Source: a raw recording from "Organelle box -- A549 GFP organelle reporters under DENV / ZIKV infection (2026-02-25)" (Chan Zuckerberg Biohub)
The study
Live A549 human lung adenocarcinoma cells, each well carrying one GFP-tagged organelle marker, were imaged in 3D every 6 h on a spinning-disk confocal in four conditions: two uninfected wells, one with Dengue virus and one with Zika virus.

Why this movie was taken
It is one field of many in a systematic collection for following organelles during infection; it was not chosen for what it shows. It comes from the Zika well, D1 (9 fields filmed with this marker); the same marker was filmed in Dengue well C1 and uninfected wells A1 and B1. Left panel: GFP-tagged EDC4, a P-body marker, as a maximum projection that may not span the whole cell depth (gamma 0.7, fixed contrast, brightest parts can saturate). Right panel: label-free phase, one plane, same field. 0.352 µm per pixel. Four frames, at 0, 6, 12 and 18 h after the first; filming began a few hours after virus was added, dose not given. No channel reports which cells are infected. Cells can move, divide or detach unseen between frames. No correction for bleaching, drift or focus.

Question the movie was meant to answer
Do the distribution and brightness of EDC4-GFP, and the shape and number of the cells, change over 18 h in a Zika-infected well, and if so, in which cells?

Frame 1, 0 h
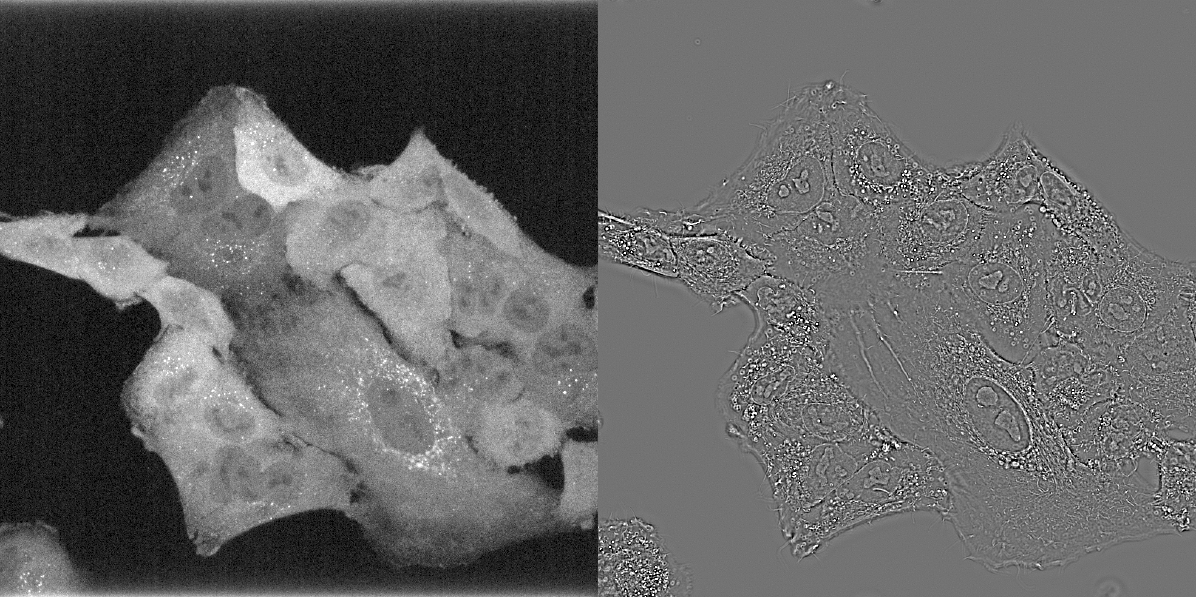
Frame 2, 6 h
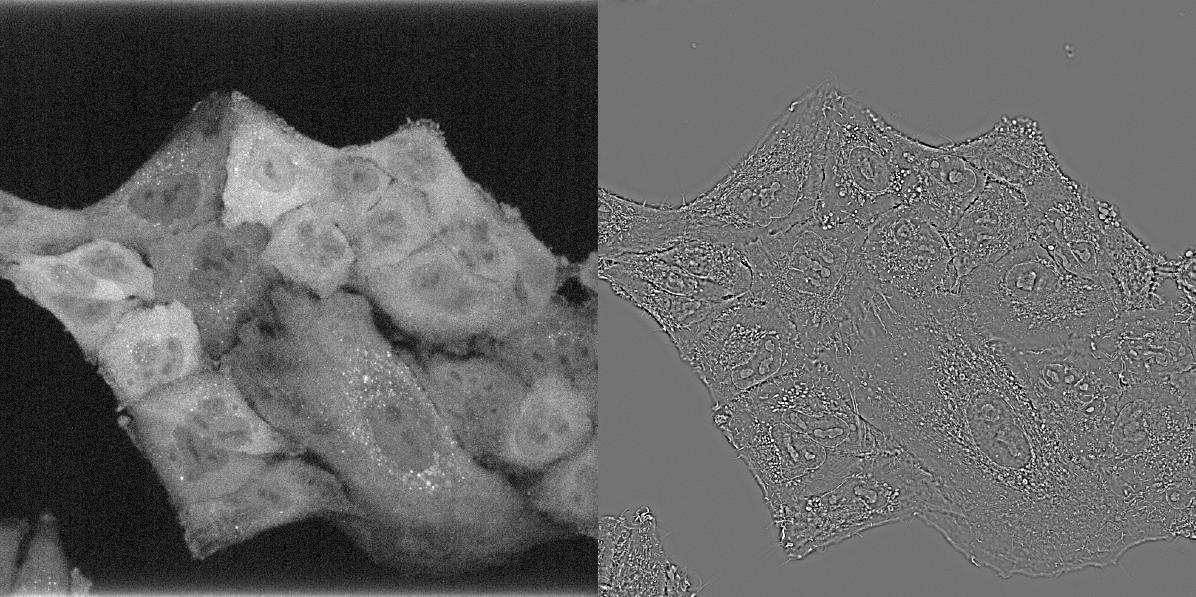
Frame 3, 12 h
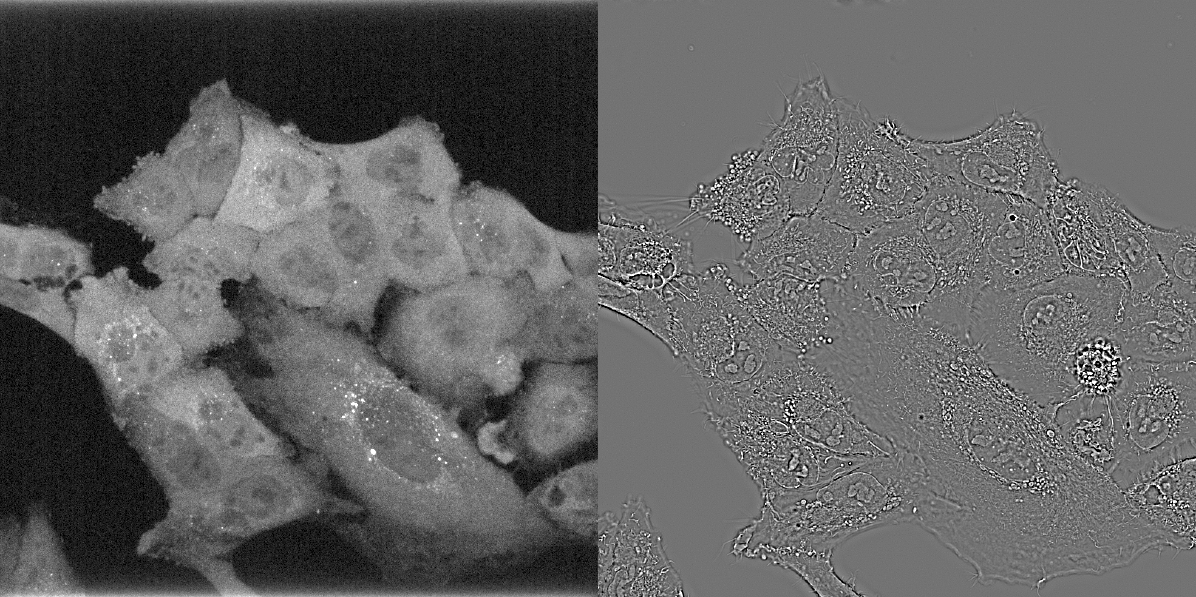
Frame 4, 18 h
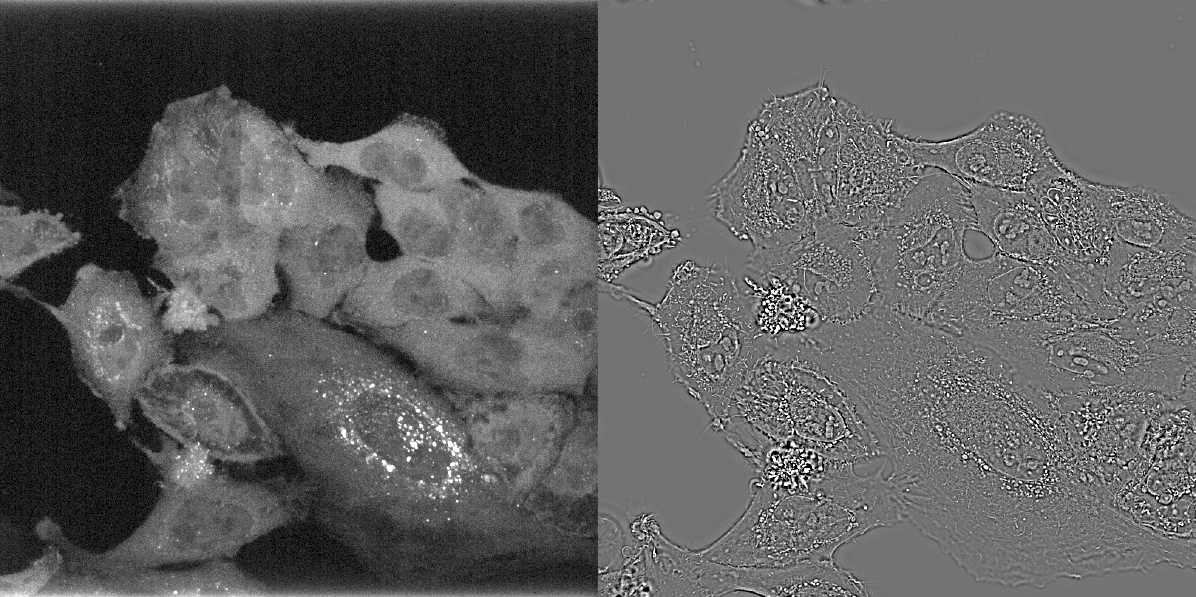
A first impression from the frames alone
EDC4 puncta dip, then coarsen strongly in one giant cell that stays spread. Seen: the dense perinuclear puncta weaken by 6 h. Some are larger and brighter at 12 h, and by 18 h they carry at least three times their 12 h signal, while the diffuse EDC4-GFP of the same cell falls more than the field does. The phase granules there hardly change, and the cell stays flat and attached. Known: P-bodies grow when untranslated mRNA accumulates. Inference: soluble EDC4 may be moving into condensates as translation falls, through stress, infection or large-cell ageing. Moderate confidence in condensation, low in a viral cause, since an uninfected cell and another Zika-well giant cell have similarly bright puncta. Autofluorescent lysosomes and focus change remain possible.

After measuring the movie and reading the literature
Bright spots grow in one giant cell
In one giant cell in a Zika-treated well, bright green spots gained about 4.5-fold in signal between 12 and 18 hours, but half or more of them lie on granules visible without any label, so they may be lysosome-like vesicles rather than growing P-bodies, and these images cannot settle which.

P-bodies are droplets of RNA and protein without a membrane, and EDC4 is one of their scaffolds. The first reader saw EDC4-GFP spots in one giant, flat cell of a Zika well dim by 6 h, then grow by 18 h, and suggested that soluble EDC4 condenses as translation falls.

The tests that would decide this, a lysosome stain, a second P-body stain and untagged cells, cannot be run here. The substitute, asking whether spots lie on granules seen in phase, gave a mixed answer.

The late rise is real in this one cell. Summed spot signal went 163k, 83k, 138k, 626k, 4.5-fold in the last 6 h and a lower bound because of saturation. A projection that misses part of the cell could contribute, and spots appear over the nucleus, but perinuclear spots alone rise about 3.4-fold. The early dip is shared by the field and by 4 of 4 control movies. Diffuse signal fell 22% against 18% for the field, a small excess.

The giant cell's spots coincide with phase granules in 4 of 4 frames: correlation 0.26-0.37, against at most 0.08 when displaced, with 50-68% of spots on a granule against 29% expected. At 18 h the brightest do so most often, 0.78. One uninfected cell with equally bright spots shows almost no such overlap, and another, full of granules, has bright green signal at only 4-10% of them. So bleed-through is unlikely.

Against me, brighter spots in ordinary cells of three uninfected fields and one Dengue field also lie on granules, 239 of 485 in all, against roughly a quarter expected. Overlap therefore does not by itself exclude P-bodies, and the contrast rests on one uninfected cell. The link with brightness is absent at 0 and 12 h, spots over the nucleus do not match granules at 12 h, and much of the brightening at granules also appears beside them.

I lean, at about even odds, to vesicle-like granules gaining green signal. P-body coarsening stays at about 30%, focus at 15%. Pigment, tagged protein in vesicles, or debris from dying neighbours are untested mechanisms. Nothing shows that this cell is infected, and a wider Zika-well shift held in only 1 of 2 fields.

No source paper exists. The nearest paper opened shows green fluorescence of lysosomal lipofuscin in senescent fibroblasts; what is left is a fast rise in one cell, of unknown identity. I score it low. A 488-nm image of untagged cells, with LAMP1 and DCP1A stains, would settle it.

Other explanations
P-BODY COARSENING (first reader; about 30%). For: the marker is EDC4; diffuse signal drops; control-well spots, presumably largely P-bodies, also lie on granules above chance, so the overlap does not exclude it, and P-bodies may dock on vesicles. Against: the giant cell's overlap exceeds that of the one uninfected cell with equally bright spots; excess diffuse loss over the field is only about 4-5%. No translation measurement exists.

FOCUS OR PROJECTION RANGE (about 15% as the main cause). For: the GFP projection may not span the cell; granules appear over the nucleus at 18 h in both channels; half-maximum width also grew. Against: phase sharpness 18.9 to 21.4, granule count nearly flat from 12 to 18 h, and perinuclear spots alone rise about 3.4x. Phase sharpness does not test GFP focus.

Ways the best explanation could work, none tested: (a) autofluorescent lipofuscin-like lysosomes, established to be green (PMC11249248), but 4.5x in 6 h seems fast (inference); (b) EDC4-GFP delivered to vesicles or unquenched there; (c) debris taken up from dying neighbours, such as the blebbing cell beside it at 12 h.

DISPLAY, BLEACHING OR BLEED-THROUGH (under 5%): contrast is fixed, the field falls as the spots rise, and an uninfected cell packed with strong phase granules has bright GFP at only 4-10% of them (displaced 2-7%).

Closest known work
NEAREST, PMC11249248 (opened by keyword): lipofuscin in senescent fibroblasts is lysosomal and fluoresces in the GFP channel, weakly. Same: possible green lysosome-like granules. Differs: fibroblasts, no virus, no tagged protein, no rise over hours. Left as new: a 4.5-fold rise in 6 h in one EDC4-GFP A549 cell, identity unknown.
PMC6199859 (opened by keyword): A549 cells become giant and flat under staurosporine. Same: cell line and form. Differs: drug-induced; passages read report no fluorescent granules.
PMC6513825 (opened by keyword): review; West Nile and Dengue viruses listed as inhibiting P-bodies, yellow fever virus as accumulation; the P-body table passage returned did not list Zika.
PMC6613768 (opened by keyword): Zika and stress-granule proteins; returned passages have no EDC4 or P-body time course.
PMC7381349 (opened by keyword): organelles in Zika-infected cells; nothing returned on lysosomes or P-bodies.
PMC9385206 (opening only): GFP is efficiently degraded in mammalian lysosomes; this counts against mechanism (b) unless degradation is impaired.
PMC12502531 (opening only): Zika impairs autophagic flux in trabecular meshwork cells; a lead only.

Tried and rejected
A cell-specific dip at 6 h: rejected, shared by the field and 4 of 4 control movies.
Granule overlap as a feature special to the giant cell, and my first verdict that P-bodies were "not supported": withdrawn after a check, where ordinary control spots overlap too.
The 1-3% figure for the granular uninfected cell used a different background and returned -inf means; replaced by 4-10%.
A general Zika-well shift of spots onto granules: 0.28 to 0.68 and 0.35 to 0.55 in two fields; under a stricter test it held in 1 of 2 (0.24 to 0.59, null 0.18 to 0.25; other 0.27 to 0.33, null 0.21 to 0.28), and some hits are vacuole rims. Not claimed.
My first label "artefact" is withdrawn: the rise is real.
The sweep in a check printed nothing and was rerun. The last search was refused, so lysosomal unquenching has no literature check.

